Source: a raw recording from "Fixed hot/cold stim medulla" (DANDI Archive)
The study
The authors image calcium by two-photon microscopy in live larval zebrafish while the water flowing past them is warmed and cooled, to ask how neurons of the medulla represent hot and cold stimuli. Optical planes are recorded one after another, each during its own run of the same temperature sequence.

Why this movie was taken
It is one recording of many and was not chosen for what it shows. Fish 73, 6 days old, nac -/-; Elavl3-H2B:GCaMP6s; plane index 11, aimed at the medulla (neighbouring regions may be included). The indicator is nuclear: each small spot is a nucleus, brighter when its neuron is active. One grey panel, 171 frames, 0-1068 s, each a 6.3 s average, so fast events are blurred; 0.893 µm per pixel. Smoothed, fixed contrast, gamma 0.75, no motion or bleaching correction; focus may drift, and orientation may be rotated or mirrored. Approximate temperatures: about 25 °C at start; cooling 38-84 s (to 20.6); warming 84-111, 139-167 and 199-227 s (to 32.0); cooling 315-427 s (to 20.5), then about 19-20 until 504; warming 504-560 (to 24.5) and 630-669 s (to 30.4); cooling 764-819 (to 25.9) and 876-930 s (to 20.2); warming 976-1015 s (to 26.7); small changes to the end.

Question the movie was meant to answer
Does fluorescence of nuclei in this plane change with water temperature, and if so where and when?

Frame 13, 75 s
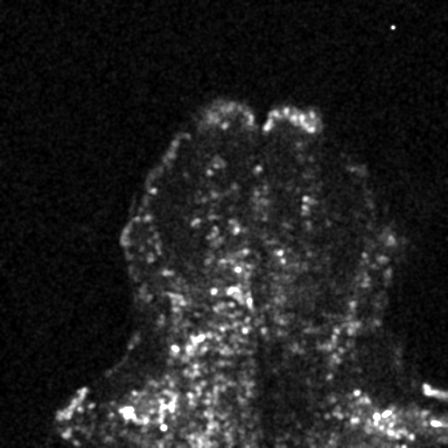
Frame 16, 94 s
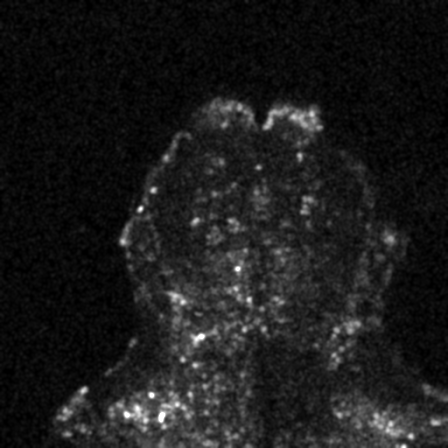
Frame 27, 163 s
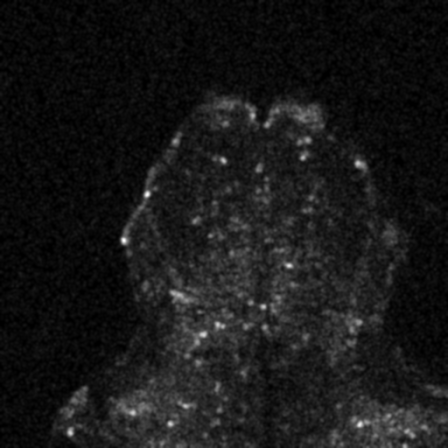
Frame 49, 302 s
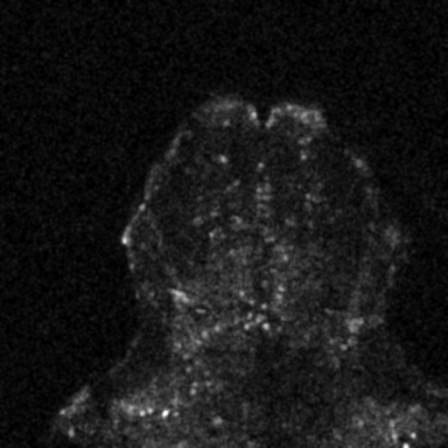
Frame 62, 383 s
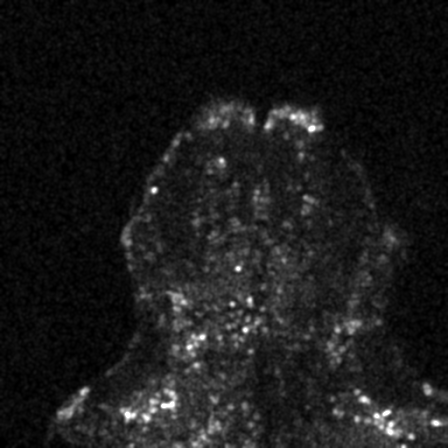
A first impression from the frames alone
The arc switches on in a narrow cold range in all three coolings, then falls to a plateau. Seen: the arc appears at about 69, 396 and 905 s, each near 24-22 °C, although ramp speed and starting temperature differ. It does not appear in the 30 to 26 °C step, and in both cold holds it falls to a lower level that lasts to about 503 and 974 s. Inference: this looks like a cold-range response with adapting and sustained parts, rather than pure rate coding. In the short first cooling it fades by 94 s while the water is probably still near 22 °C, so the off point may depend on direction or on exposure time. Temperature-locked depth change remains the main alternative.

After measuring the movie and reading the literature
Cold-activated fish brain cells fade in steady cold
In one larval zebrafish a small arc of cells beside the brain's midline lit up in all three coolings as the water passed about 23-22 °C and dimmed to roughly half in both periods of steady cold, a pattern shared by many cold-activated cells in this fish but only some in four others.

What cannot be tested comes first. The recording has three coolings at nearly one speed, two cold holds, one plane and no behaviour record, so it cannot separate sensitivity to cooling rate from slow adaptation, nor fully exclude a change of depth.

What is seen is solid. After registration and local background subtraction, the arc beside the midline rises from about 0.07 to 0.43-0.48 in 3 of 3 coolings, with noise SD 0.018, crossing half-maximum at 22.1, 23.0 and 21.7 °C. It does not respond from 30 to 26 °C, and it sits lower in 2 of 2 holds. Pixels that never clip give 0.59 and 0.46 of peak. Two corrections apply. Ramp speeds barely differ. And the fall belongs to 2 of the 3 arc nuclei I could separate; the third rises during the holds. Two close neighbours were on near 27 °C in the second cooling, so there is no common cold range.

The same cold test passes 147 nuclei in this plane and 91, 42, 41 and 58 in four of five other fish; the fifth was too unstable. Shifted controls were mostly near zero, but reached 13 and 11 in two movies. The fall in steady cold is less general: 121 and 91 of 147 here and 49 and 46 of 58 in one fish, but as few as 7 of 42 in another. Brightness at 20-22.5 °C was higher in cooling than rewarming in most nuclei in most comparisons, failing in one (16 of 41).

What does this encode? My in-sample fits favoured a rate signal gated below 23 °C. Held-out prediction removed that preference: adapting level 0.78, level plus gated rate 0.76, level alone 0.68, rate alone 0.02.

Depth change remains the main rival. Tissue moves with temperature, and shift and focus alone predict held-out coolings at 0.60. Three episodes argue against it: the arc jumps while the focus proxy barely changes, falls while the proxy is flat, and holds while the proxy falls. The proxy is imperfect, so I leave this at about 15%. Clipping, averaging and smoothing could blur or compress the response but not make a decay of tens of seconds.

The nearest paper opened, PMC8374708, describes mouse lamina I neurons with cooling thresholds of 23 ± 5 °C that decline in steady cold and ignore starting temperature. Only species, region and slow ramps are left as new. No source paper was found. This is an expected response class in a dataset designed to find it; spiking, identity and mechanism are inferred or untested.

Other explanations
1. Temperature-locked depth or focus change (about 15% as main cause). For: lateral shift tracks temperature (r 0.85, -0.95; 3.2-3.4 px). Pattern correlation near the arc falls to about 0.5 between 31 °C and cold. A focus proxy correlates 0.72 with the arc. A quadratic model of shift and focus alone fits the arc at R2 0.83 in sample, 0.60 held out, not far below a temperature-level model (0.68). Against: the arc jumps 0.19 to 0.46 between frames 11 and 12 while the proxy goes 0.02 to 0.04; over frames 149-155 the arc falls 0.48 to 0.27 with the proxy 0.09-0.10; over frames 71-81 the proxy falls 0.18 to 0.05 with the arc near 0.3. Near the arc some nuclei rise and others fall (hold/peak 0.09-3.6). The proxy comes from rostral tissue and is partly cold-modulated; local tilt is not excluded.
2. GCaMP temperature dependence (<5%): does not fit a several-fold, direction-dependent change in some nuclei only.
3. Movement or arousal in the cold (about 10% contributor): no tail record. The 603 s event lights other nuclei, while the arc trace reaches 0.10.
4. Non-specific cold calcium surge (PMC8996001, cooling to 11 °C; <5%): here changes repeat, reverse and are nucleus-specific.
5. Processing: clipping compresses peaks, so it would hide rather than create the fall. 6.3 s averaging and 1.3 px smoothing blur onset and merge touching nuclei, but cannot create a decay lasting tens of seconds. One fixed contrast was used, so no rescaling per frame. Movement between planes is rival 1.

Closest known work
Nearest, opened: PMC8374708 (passages), mouse lamina I projection neurons. Same: mean cooling threshold 23 ± 5 °C, responses decline in maintained cold, depend on end rather than starting temperature, collapse on rewarming. Differs: mouse spinal cord, skin stimulus, 2 °C/s ramps, more complete decline. What is left as new is only the animal and region: a larval zebrafish plane aimed at the medulla, with slow whole-water ramps.
PMC9946826 (passages): mouse cortex, transient and sustained cool cells, relative coding of cooling. Differs: region, species, fast ramps.
PMC9358291 (passages): fly larva cold neurons with rate-dependent peak and temperature-dependent steady state, explained by a TRP inactivation model. Differs: primary sensory cells; -0.1 °C/s, close to the speed here, gave no distinct peak.
PMC8996001 (passages): larval zebrafish calcium surge on cooling to 11 °C. Same animal and region; differs in being widespread and non-specific.
PMC13171105 (passages): cold-selective lamina I cells in mouse; context only.
PMC13121368 (passages): zebrafish whole-brain mapping; cites preoptic temperature work only.
PMC10624821 (abstract only): Drosophila second-order ON transients.

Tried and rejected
Dropped: my preference for a gated-rate mechanism (held-out tie with adaptation). Rejected: pure rate coding (held-out R2 0.02) and level alone as sufficient (0.68). Rejected: 'ramp speed differs'. Not fully rejected: depth change (motion/focus model held-out 0.60). Shift-matched frames were indecisive, since shift and temperature covary. Earlier per-nucleus plateau ratios used a maximum and so exaggerated decay; replaced by window means. Arc as special to this spot: rejected, 147 nuclei pass the same cold test. No zebrafish medulla cold-coding paper found; an index-limited negative.

